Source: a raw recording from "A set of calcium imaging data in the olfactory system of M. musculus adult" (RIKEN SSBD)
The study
Two-photon GCaMP calcium imaging in living adult mice, at several stages of the olfactory system: sensory neuron cell bodies, their axon terminals in olfactory bulb glomeruli, and mitral/tufted cell dendrites and cell bodies. The collection was made to compare activity during nasal airflow and during odors at several dilutions.

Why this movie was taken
It is one trial (field anterior2, trial 2) of a series with airflow at rates 50, 100, 200 and 300 (probably mL/min); here 50. It films mitral/tufted cell dendrites in glomeruli; the GCaMP variant and genotype are not recorded. Both panels show the same 509 x 509 µm field, 1.99 µm per pixel. Left: fluorescence in gray. Right: dF/F against the mean of 0-9 s: black no change, red +30%, yellow +80%, white +150% or more, blue -25%, cyan -50%. There are 104 frames, 0.429 s apart, from 0.0 to 44.2 s, as a 3-frame running mean. Stimulus times are not recorded; onset is inferred at about 13 s from other sampled trials, and the end is unknown. There is no motion or bleaching correction. The scan is too slow to resolve sniffs; fast flicker or banding may be aliasing. The recording was not chosen for its content.

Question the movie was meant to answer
Does fluorescence in the mitral/tufted dendrites change during airflow at this rate, and if so where, when and in which direction?

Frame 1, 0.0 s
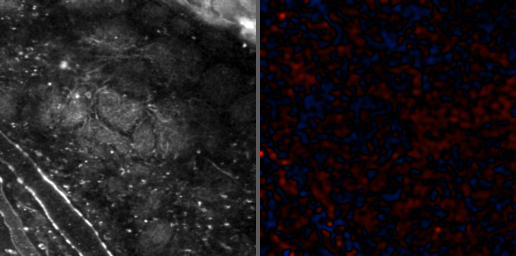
The mitral and tufted cells, the output neurons of the olfactory bulb, each send an apical dendrite into a glomerulus, where it branches into a tuft. There, sensory axons that in mice generally share one odorant receptor release glutamate onto the tufts, while periglomerular and short-axon cells inhibit both the axon terminals and the dendrites. GCaMP in the dendrites reports calcium entering during synaptic drive and spiking, so each glomerulus gives a pooled readout of its sister cells. Here the tufts form a cluster of rounded, finely textured glomeruli, roughly 50 to 90 µm across, with thin dendritic processes skirting and entering them. Large vessels with bright walls and dim lumens cross one corner; the scattered bright puncta are probably autofluorescent.

Airflow will test whether output dendrites respond without added odor. In other work, many sensory neurons respond to mechanical pressure as well as odorants, and airflow can also change sniffing, so excitation or net inhibition is possible.

At present the system is in its pre-stimulus state. Resting calcium and indicator level make the glomeruli visible, but dF/F shows only weak, mixed patches that outline no glomerulus. Near-zero change is partly expected, because this frame belongs to the baseline; the stronger spots along the vessel walls probably reflect slight tissue movement.

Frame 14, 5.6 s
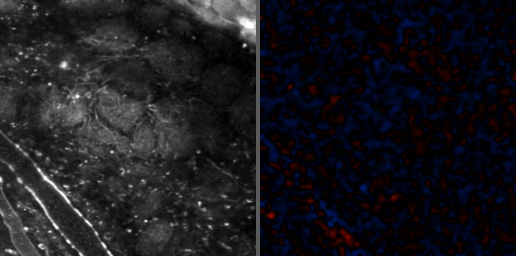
The mitral and tufted dendrites stay at rest through these first seconds: no glomerulus develops a calcium rise or fall that lasts. Weak dF/F patches come and go within about a second. The dim tissue beside the main cluster goes from slightly positive to slightly negative and back by 1.7 s, and a faint rise over part of the cluster at 2.6 s is gone by 3.9 s. None of them reliably outlines one tuft, as shared drive to sister cells should.

Resting output neurons are probably not silent. In other work, breathing alone drives rhythmic glomerular input, but here scanning and averaging would blur or alias it, so these patches could be undersampled breathing rhythm, small movements or noise in dim tissue. Paired gains and losses along the vessel walls persist, supporting slight movement there. This flicker sets the floor that any airflow response must exceed, in size, duration and match to glomerular borders.

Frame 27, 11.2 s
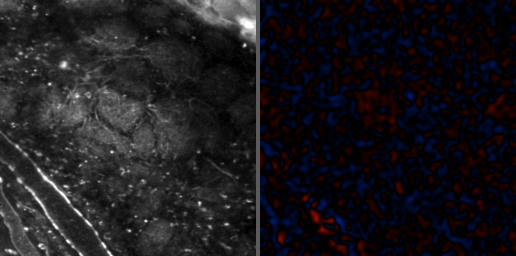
The mitral and tufted dendrites are still at rest, but some of their flicker now looks organized by glomerulus. The isolated glomerulus away from the cluster brightens faintly at 8.6 s and is back by 9.4 s. A small glomerulus at the lower edge of the cluster dips at 7.3 s and is slightly raised at 8.6 s. At 10.3 s weak gains cover the lower cluster while its dim neighbors dip, and by 11.2 s the faint gain lies over the central glomerulus instead.

Patches of glomerular size suggest weak calcium fluctuations shared by sister dendrites, probably undersampled breathing-driven input or spontaneous activity, which noise alone would be less likely to produce. Small focus shifts remain possible. The changes are near the bottom of the scale and do not persist, so none counts as a response. Because 11.2 s precedes the inferred airflow onset, matching one glomerulus cannot by itself identify an airflow response; size and persistence must also exceed this flicker.

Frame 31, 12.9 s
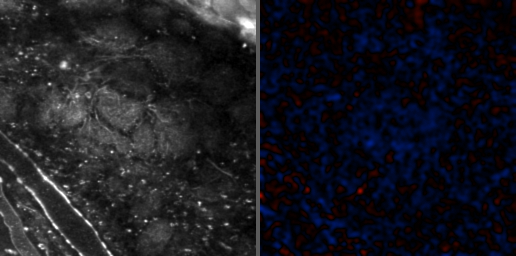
The mitral and tufted dendrites of the central glomerulus lose their weak calcium gain, and the cluster then drifts slightly below baseline. The gain holds from 11.2 to 12.0 s, longer than most earlier flicker, and is gone by 12.4 s; the isolated glomerulus brightens faintly at 11.6 s only. A small loss begins at the lower edge of the cluster by 12.0 s and by 12.9 s covers the central glomerulus, its neighbors and dim tissue beyond, without following any one glomerular border.

A dip across several glomeruli could mean that sensory drive to many output neurons has briefly fallen, or that inhibition through periglomerular and short-axon cells has grown. A slight focus shift is just as plausible, since the dip includes dim tissue between and beyond glomeruli. It remains well short of -25% and starts before the inferred onset, although that time is approximate and frame averaging blurs timing. It is a candidate decrease, not yet an airflow response; persistence would strengthen it.

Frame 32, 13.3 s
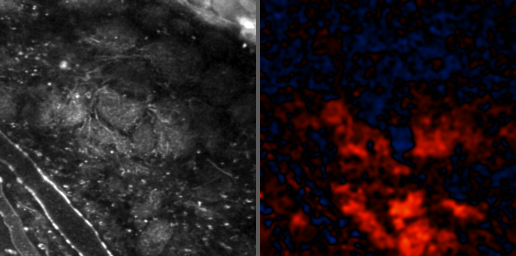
The mitral and tufted dendrites of many glomeruli now gain calcium almost together, the first change clearly above the resting flicker and close to the inferred airflow onset. The isolated glomerulus and the fainter tuft tissue beside it rise most, to about +25 to 35%, and the two flanks of the main cluster also brighten, by about +12% on average. Sensory axons probably began releasing glutamate onto these tufts, driven by mechanical sensitivity, altered sniffing or trace odor in the air.

One small glomerulus stays slightly below baseline between brightening neighbors, with a sharp border. That mosaic and the steady anatomy argue against tissue movement as the main cause. Its sister cells probably get weaker input or more inhibition, but this frame cannot show active suppression. The central glomerulus and all the tufts above it also lag, probably because the scan reached them before onset: the rise is stronger the later a line is scanned. Frame averaging dilutes this first rise. The dip at 12.9 s has therefore reversed only in the lower, later-scanned part of the cluster; the upper tufts still sit about 3% below baseline.

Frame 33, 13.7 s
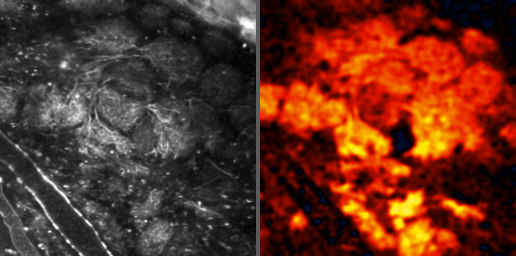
The mitral and tufted dendrites are now excited across nearly the whole field. Tufts in the lower cluster and the isolated glomerulus reach about +60% on average and +80% in their brightest parts, those in the upper cluster about +30 to 40%, and thin apical dendrites entering the glomeruli brighten too. Vessel lumens stay near zero, which argues against a change in illumination. Such broad recruitment suggests a drive shared by many receptor types, probably mechanical sensitivity or altered sniffing, more than a trace odor; in other work airflow recruits the bulb more broadly than odors do [PMC12506969].

The upper tufts' delay at 13.3 s now looks mostly like scan order, and frame averaging may still understate their rise. The central glomerulus is different: at about +25% it stays weaker than flanking tufts at the same scan level, so its sister cells probably receive less drive or more inhibition. The small glomerulus between strong responders remains at or slightly below baseline. Its cells clearly do not share the excitation; lateral inhibition through periglomerular and short-axon cells could hold them down, but weak sensory input would also fit.

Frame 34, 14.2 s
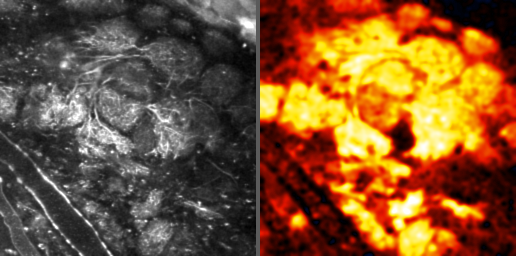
The mitral and tufted dendrites go on gaining calcium, and the upper cluster has largely caught up. Most tufts there are now at about +80% or more, and the strongest lower tufts approach +150%. This supports scan order as the main cause of the earlier upper delay. Three-frame averaging would stretch an abrupt onset into a ramp like this, so the underlying rise may be faster, with sustained sensory release and dendritic spiking probably both contributing.

The central glomerulus is rising too, but to only about +50%, while the tuft just above it is clearly stronger. Its weakness is therefore a real difference in gain, and lower sensory input or stronger local inhibition could explain it.

The small glomerulus has moved from slightly below baseline to near zero. That weakens any case for active suppression below rest, although out-of-focus light from its bright neighbors could hide a small decrease. Its output cells still do not share the excitation.

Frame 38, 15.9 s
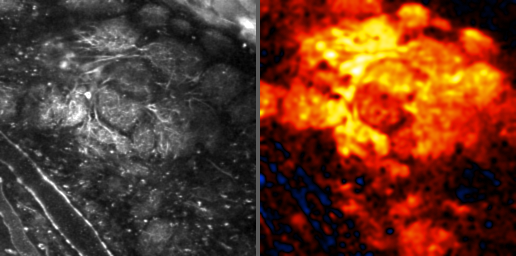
The mitral and tufted dendrites reach their calcium peak at about 14.6 to 15.0 s, when many tufts exceed +100% and the strongest reach the top of the scale, then decline. By 15.9 s much of the cluster is at +30 to 80%, and the small tufts beyond its lower edge have fallen to about +30% or less. Drive is therefore probably dropping, through sensory adaptation, growing inhibition or the end of airflow; indicator decay and frame averaging stretch the fall. The upper tufts stay higher, which scan order may partly explain.

The small glomerulus joins late: its dendrites climb from near zero at 14.2 s to about +30% at 15.0 s and hold there while their neighbors fade, so stray light from those neighbors is unlikely to explain the gain. This revises the earlier view that its cells do not share the excitation; weaker, slower input or release from early inhibition could delay them.

Small losses along the vessel suggest slight movement.

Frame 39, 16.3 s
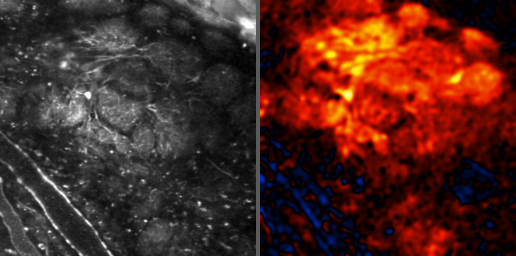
The mitral and tufted dendrites are losing calcium quickly across the field, so the drive that excited them has probably fallen sharply. Within one frame the flank of the cluster nearest the small glomerulus drops from about +45% to about +20%, perhaps close to what indicator decay alone allows. The upper tufts still hold about +30 to 60%, which fits their earlier sampling in each scan. The opposite flank also stays higher, at about +35%, than tufts at the same scan level, so some glomeruli do keep more calcium.

The central glomerulus loses little and now matches its neighbors: its sister cells rose less and fall less. The small glomerulus fades too, so its late gain was brief.

A small ring-shaped body with a short process, among the tufts beside the central glomerulus, goes against this trend: its calcium reaches its maximum only now, above +110%. It is already visible as a ring at rest, as expected if indicator is excluded from a nucleus, so it is probably a juxtaglomerular cell firing longer than the tufts around it.

A patch of dim tissue beyond the cluster, roughly glomerulus-sized, dips slightly below baseline. Its output cells may be inhibited, but the dip is within resting flicker and fainter losses also spread along the vessel.

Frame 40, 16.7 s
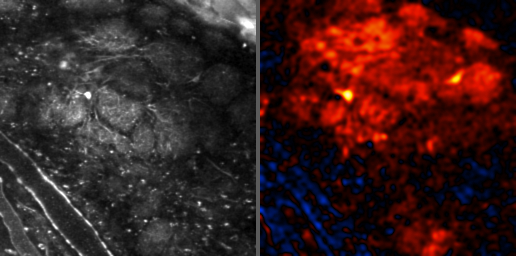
The mitral and tufted dendrites keep losing calcium, and the fall now reaches the upper cluster, where tufts drop from about +30 to 60% to roughly +15 to 35%. Following the lower flank by about one frame fits scan order, so drive probably fell across the field at nearly one time. Calcium roughly halves within one frame, perhaps close to passive clearance and indicator decay with little input left.

The central glomerulus does not share this loss. It holds near +20 to 25% and now exceeds the flank beside the small glomerulus, which is down to about +10%. Its sister cells probably keep some drive, or clear calcium more slowly; its weak peak therefore did not mean a brief response.

The ring-shaped cell stays near its peak while tufts fade, which favors continued firing or slow clearance in that one cell. The large vessel begins to dilate: its two walls move apart by about 1 µm while the tissue along it darkens. Dilation on both sides, seconds after strong activity, is what functional hyperemia would produce, and blood filling more of the light path could explain the losses there. The dip beyond the cluster breaks into patches, weakening the case for glomerular inhibition.

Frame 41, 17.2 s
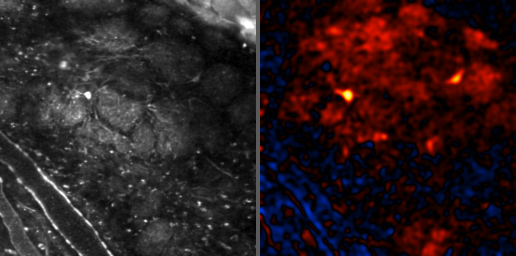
The mitral and tufted dendrites go on clearing calcium, and the cluster now approaches rest. The uppermost tuft falls to about +20%, and most of the rest of the cluster is at +10% or less, with the small glomerulus nearly back to baseline. No fresh drive is visible, so passive clearance and indicator decay probably dominate.

The central glomerulus falls to about +10%, so the slower decline inferred at 16.7 s amounts to only about one frame, not lasting drive. The opposite lower flank and the isolated glomerulus average about +7%, with scattered spots near +25%, so only small differences in input or clearance remain.

The ring-shaped cell barely fades, staying near +100%, while a spot on a branched process beyond the cluster declines from about +90% to +75%, still more slowly than the tufts. Both are probably single cells or processes that fire longer or clear calcium slowly. Losses spread through dim tissue and along the vessel without glomerular borders while the vessel goes on widening, which favors activity-driven dilation over inhibition of output cells.

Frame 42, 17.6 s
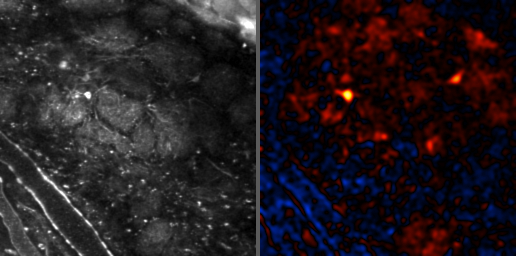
The mitral and tufted dendrites have nearly finished clearing their calcium. Most of the main cluster is now near zero, the uppermost tuft keeps about +10%, and the isolated glomerulus stands out only as a weak patch of about +6%. The slowing decline fits clearance and indicator decay without fresh drive, so the response was a single transient of about 4 s. This trial does not record when airflow ended, but in trials of the same field at higher rates the excitation is held until about 23.5 s and then drops. If the airflow has the same timing here, it is still on, and adaptation or inhibition ended this response.

The lower part of the small glomerulus slips slightly below baseline. Its sister cells may be inhibited after their late, weak gain, but the dip is no larger than resting flicker.

The ring-shaped cell stays near +95% while the tufts around it fade, and its gain includes a short process, as expected of a juxtaglomerular cell holding calcium. The spot on the branched process fades further but remains high.

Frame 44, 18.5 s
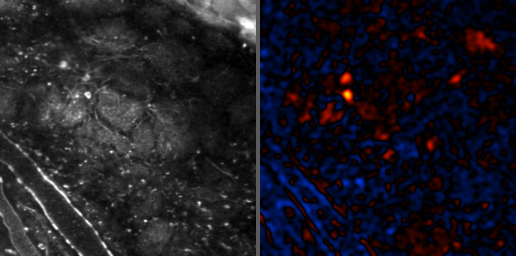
The mitral and tufted dendrites have returned to resting calcium, and some now dip slightly below it. Gains in the upper tufts are nearly gone by 18.0 s, and by 18.5 s losses of only 1 to 2% run across them; the isolated glomerulus keeps about +3%. Reduced firing after the burst could cause so small an undershoot, but its spread into dim tissue suits a blood-volume or focus change equally well.

The large vessel is now at about its widest, with both walls displaced outward and its width up by about 1.5 µm, or 3%, some 5 s after onset. Tissue along it is about 6% dimmer. Dilation this late after a burst of dendritic activity is probably functional hyperemia, in which active tissue calls for more blood.

The lower part of the small glomerulus stays about 5% below baseline, with fairly sharp edges beside gains. Its persistence makes local inhibition more plausible than at 17.6 s, though still weak.

A glomerulus-sized patch near the far vessel holds about +15% while its neighbors clear, probably from prolonged drive there. The ring-shaped cell fades to about +60% while a rounded body beside it climbs to about +35%, so the two are probably separate juxtaglomerular cells with their own timing.

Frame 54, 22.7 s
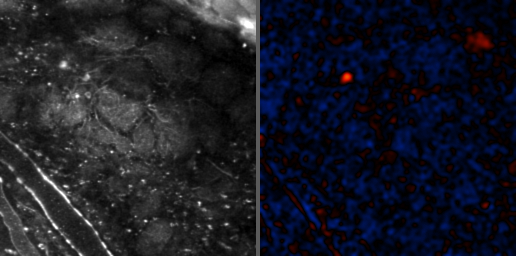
The mitral and tufted dendrites of the main cluster remain at rest, with no second field-wide rise. The uppermost tuft gains about +5% from 19.7 to 20.6 s and relaxes by 21.5 s, only slightly more than resting flicker. The isolated glomerulus loses its last gain by 19.3 s.

Activity persists in a few places. The glomerulus-sized patch near the far vessel holds about +15% until 21 s and declines to about +9% by 22.7 s, probably from lingering input or slow clearance. The ring-shaped cell fades to near baseline by about 21 s, while the rounded body beside it peaks near 20.6 s at about +80% and falls to about +30%. Such opposite timing in neighbors, in a field that shifts by less than 1 µm, favors separate juxtaglomerular cells over a focus change.

The large vessel narrows again, its extra width down to about 0.6 µm by 22.7 s, and the paired signals at its walls weaken with it. The dilation was therefore transient, outlasting the dendritic response by several seconds as blood-flow responses do.

The lower part of the small glomerulus stays about 6% below baseline, against about 1% for its surroundings. Local inhibition or reduced input is a reasonable candidate, but the change is small and a slight focus shift could still contribute.

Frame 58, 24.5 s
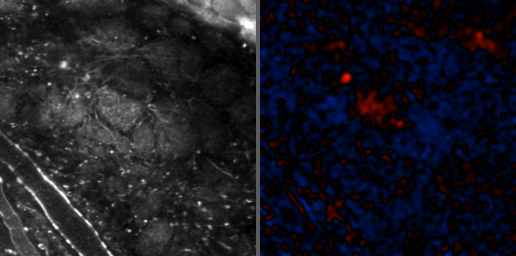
The output dendrites of the central glomerulus gain calcium on their own, about 10 s after the airflow response began. A weak, patchy rise at 23.2 s fills most of this tuft by 23.6 s and reaches about +7% on average, up to +15% locally, by 24.5 s. It exceeds the resting flicker in strength and duration and largely stops at the glomerular border, so drive shared by its sister cells is more likely than a focus shift. Its sensory axons probably released more glutamate or local inhibition eased. At higher rates in this field the sustained excitation ends at about this time, so the airflow may just have stopped; but in two repeats at this rate the central tuft is raised earlier, so the gain need not be an offset response.

The flank beyond the small glomerulus meanwhile slips to about 5 to 6% below baseline, lower than the field around it, while the small glomerulus itself recovers from about -5% to -2%. Lateral inhibition from newly active neighbors could contribute, but the change is near the size of resting flicker.

The rounded juxtaglomerular body keeps fading, to about +25%, while the patch near the far vessel stays at about +9%. Its persistence favors continuing input over slow clearance alone.

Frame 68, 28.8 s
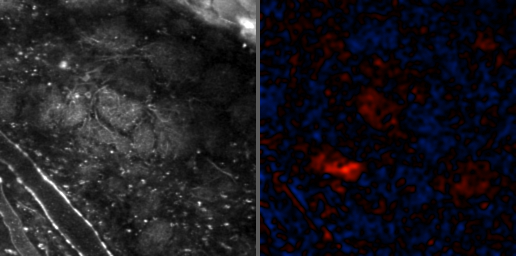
The output dendrites are now active glomerulus by glomerulus, each on its own schedule, unlike the nearly synchronous rise at airflow onset. The central glomerulus weakens to about +2% by 26.2 s, gains again to about +8% by 27.0 to 27.5 s and still holds about +6% at 28.8 s. That second rise fits the tuft border closely, so its sister cells probably received renewed sensory drive or brief release from inhibition, not just slow clearance. While it rises, the flank beyond the small glomerulus dips as a compact patch to about -7%, then partly recovers, which suits reduced input or lateral inhibition better than bleaching.

A new patch of glomerular size appears in dim tissue between the cluster and the large vessel: faint at 26.6 s, clear by 27.5 s and about +13% by 28.8 s, with a core above +30%. It has no matching loss beside it, making displacement less likely. Another dim patch across the field begins near 27.9 s and reaches about +5%. Both patches rise at similar times in other trials of this field at several rates, so their late onsets are probably tied to the airflow, as delayed or offset responses of particular receptors, more than spontaneous.

The rounded juxtaglomerular body nears baseline, and the patch near the far vessel weakens to about +4%.

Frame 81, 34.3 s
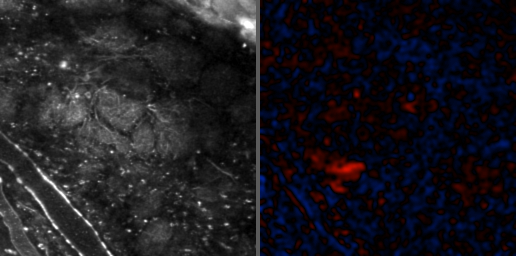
The output dendrites keep activity in separate glomeruli, each ending on its own schedule. The central tuft still holds about +5 to 8% through 30.5 s, then falls to about +1% by 30.9 to 31.3 s.

The dim patch between the cluster and the large vessel is the exception: it peaks at about +16%, with a core near +38%, at 29.6 to 30.5 s, holds about +12 to 15% until 33 s, and has begun to decline by 34.3 s, to about +11%. More than 6 s above baseline is far longer than the post-onset clearance, so sustained sensory drive or repeated bursts probably maintain it. The patch across the field holds about +5% until 33.5 s, then weakens, and the one near the far vessel has cleared. The rounded juxtaglomerular body brightens briefly again, to about +15% near 30 s, without the tufts around it, which supports activity of its own.

The uppermost tuft stays about 3 to 5% below baseline as a compact patch until 33 s, then recovers by about 34 s. The cluster flank beyond the small glomerulus dips to about -6% at 29.6 and again at 31.3 to 31.8 s while the small glomerulus stays slightly raised. Such local borders suit reduced input or lateral inhibition better than bleaching, but these changes remain close to flicker.

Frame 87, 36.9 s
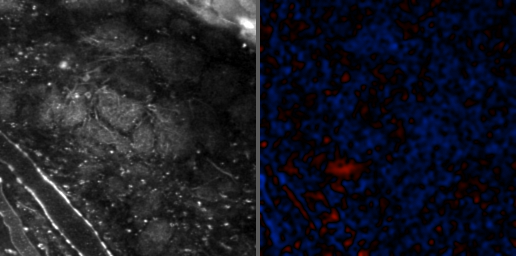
The last strongly active output dendrites, in the dim patch between the cluster and the large vessel, are losing calcium gradually. The patch falls steadily from about +11% at 34.3 s to about +5% at 36.9 s, and its core from about +26% to +16%, while its arm toward the cluster flank drops close to the noise. After the airflow response, calcium fell by about half in a single frame, so this much slower decline suggests that sensory drive or repeated bursting is tapering, not stopping at once. The arm reaching the noise first could mean that two neighboring tufts contribute, or only that it was weaker to begin with.

The cluster flank nearest that patch returns to baseline by about 36 s. The patch across the field is nearly gone, and the uppermost tuft dips again from about 35.2 s, to about -6%. Reduced input or inhibition could explain that compact dip, but losses of 2 to 4% now spread across much of the field, so slight movement or focus drift remains a strong rival.

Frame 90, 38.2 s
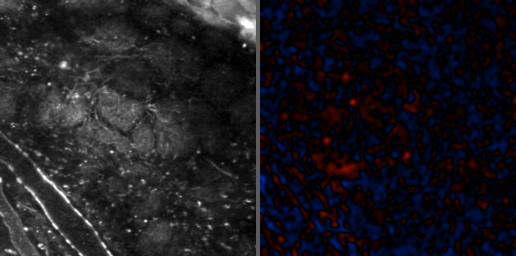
The central glomerulus's output dendrites gain calcium weakly again, now together with the small glomerulus beside it. Both rises start near 37.3 s and are clearest at 37.8 s, averaging only about +4% and +2%; by 38.2 s the central tuft is breaking up while the small one keeps a rim-like gain. A brief shared input, perhaps a breath, is plausible, but this is barely above flicker and frame averaging could stretch one short event this long. Spots on puncta and on the dendrites entering beside the central tuft brighten too, so a slight focus shift may contribute.

The dim patch near the large vessel pauses in its decline: it stays at about +5%, its core near +15%. A change this small rises with the rest of the field, so it does not show fresh bursting; the slow tapering of its drive still fits.

The uppermost tuft's dip shrinks from about -6% to -1% and the field-wide losses largely recede. Bleaching does not reverse, so a focus change or a real fall in activity explains them better.

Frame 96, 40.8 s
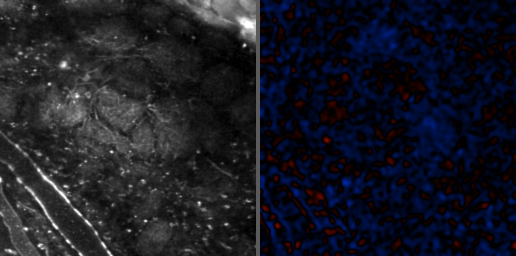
The sustained drive to the dim patch between the cluster and the large vessel finally ends. Its output dendrites fall from about +6% at 38.2 s to weak fragments by 39.5 s and to baseline by 40.3 to 40.8 s, with no rebound. The loss is no faster than before, so it completes a gradual taper that began near 33 s rather than marking an abrupt stop.

The central and small glomeruli lose their brief gain by 39.1 s. The flank tuft on the opposite side of the central glomerulus from the small one instead gains about +3%, up to +10% locally, at 38.6 to 39.5 s and fades by 40.8 s, so its weak input is probably separate.

The flank beyond the small glomerulus dips from 38.6 s and the uppermost tuft from about 39.5 s, both about 6% below baseline at 40.8 s. Their repeated, fairly compact, separately timed dips suit intermittent inhibition or lost input, though spreading field-wide losses keep a focus shift plausible.

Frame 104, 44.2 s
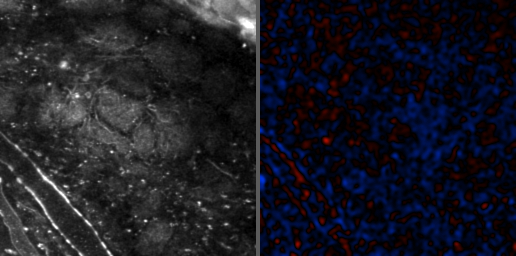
The mitral and tufted dendrites end the recording close to resting calcium, with no new strong activity. The uppermost tuft's dip, about -7% at its deepest, lasts through 41.6 s, thins by 42.5 s and is nearly gone by 42.9 s. The flank beyond the small glomerulus recovers partly by 42.9 to 43.3 s, then dips again to about -6% by 44.2 s while the small glomerulus beside it stays at baseline. Intermittent inhibition or lost input could cause such local, reversible dips, but they stay near flicker, and paired signals strengthening along the vessel, whose width is back to normal, keep slight movement possible. Recovery to near baseline also limits how much bleaching could have contributed.

The dim patch near the large vessel stays at baseline, so its sustained drive has not resumed in view. Overall, the clearest response is a nearly field-wide increase close to inferred airflow onset, lasting about 4 s, with glomeruli differing in strength and timing and a dilation of the large vessel following it. Later activity was weaker and confined to separate glomeruli, yet it recurs at similar times in repeat trials, so it is probably linked to the stimulus; clear suppression was not established.

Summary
Mitral and tufted cells carry the olfactory bulb's output. Sensory axons excite their dendritic tufts within glomeruli, while local interneurons inhibit both. GCaMP reports the resulting dendritic calcium.

Until about 12.9 s the tufts showed only weak flicker. At 13.3 s, near the inferred airflow onset, calcium rose almost together across most glomeruli, peaking at about 14.6 to 15.0 s with many tufts above +100%. Sensory drive, from mechanical sensitivity, altered sniffing or trace odor, probably caused this. The central glomerulus rose less, and the small one beside it only joined late, at about +35%. Calcium then fell quickly and was near rest by 18.0 to 18.5 s, while a few cell-like bodies stayed bright longer. From about 16.7 s the large vessel dilated, by about 1.5 µm (3%) at 18.5 s, and narrowed again by about 25 s, probably functional hyperemia.

Later activity was local and weak. The central glomerulus was raised by about 5 to 8%, with a brief lull, from 23.6 to 30.5 s, and a dim patch near the large vessel, by up to 16%, from 26.6 s until 40 s. By 44.2 s the field was near baseline.

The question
Yes for direction, place and time; cause less certainly. Fluorescence in the output dendrites clearly increases across nearly the whole field from 13.3 s, is broad at 13.7 s, peaks at 14.6 to 15.0 s and is mostly gone by 17.6 to 18.5 s. The small glomerulus is the clearest exception at 13.7 s, but it gains weakly by 15.0 s. Two other trials at this rate repeat this transient. At rates 100 to 300 in the same field the first peak is about as large, but a sustained part, larger at the higher rates, lasts until about 23.5 s, so this trial's early decay probably reflects adaptation or inhibition and not the end of airflow. Because the peak does not grow with rate, a valve pulse or sniff at onset could drive it. No clear suppression was established: dips of about 5 to 7% in the small glomerulus (18 to 23 s) and the flank beyond it (26.6 to 27.5 s) are compact, and similar weak dips appear in repeats, but they are near resting flicker. Neither airflow onset nor its end was recorded, and without a no-flow control the rise cannot be firmly assigned to airflow.

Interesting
The small glomerulus stays near zero at 13.7 s while its neighbors are strongly active, then gains about +35% by 15.0 s. Its late, weak rise repeats in other trials, so it is a property of this glomerulus. Its receptor may respond weakly to airflow, or early inhibition may delay its cells; the cause is uncertain. Imaging sensory terminals, with and without GABA receptor blockers, would separate these.

The dim patch near the large vessel stays active for about 13 s, starting long after the field-wide transient. It rises at nearly the same time in other trials, whatever the rate, which favors a delayed or offset response of one receptor over spontaneous bursting. Varying airflow duration, with clean-air and no-flow trials and breathing recorded, would test this.

A ring-shaped cell among the tufts peaks at 16.3 s, after the tufts, and fades by about 21 s as a rounded neighbor peaks at 20.6 s. The order repeats in two other trials at this rate; at 200 and 300 the neighbor's late peak moves to about 28.5 s, after the longer excitation ends. These are probably juxtaglomerular cells, the second perhaps responding when excitation ends, as some do after odors [PMC3578271]. Fast volumetric imaging and cell-type labeling would help.

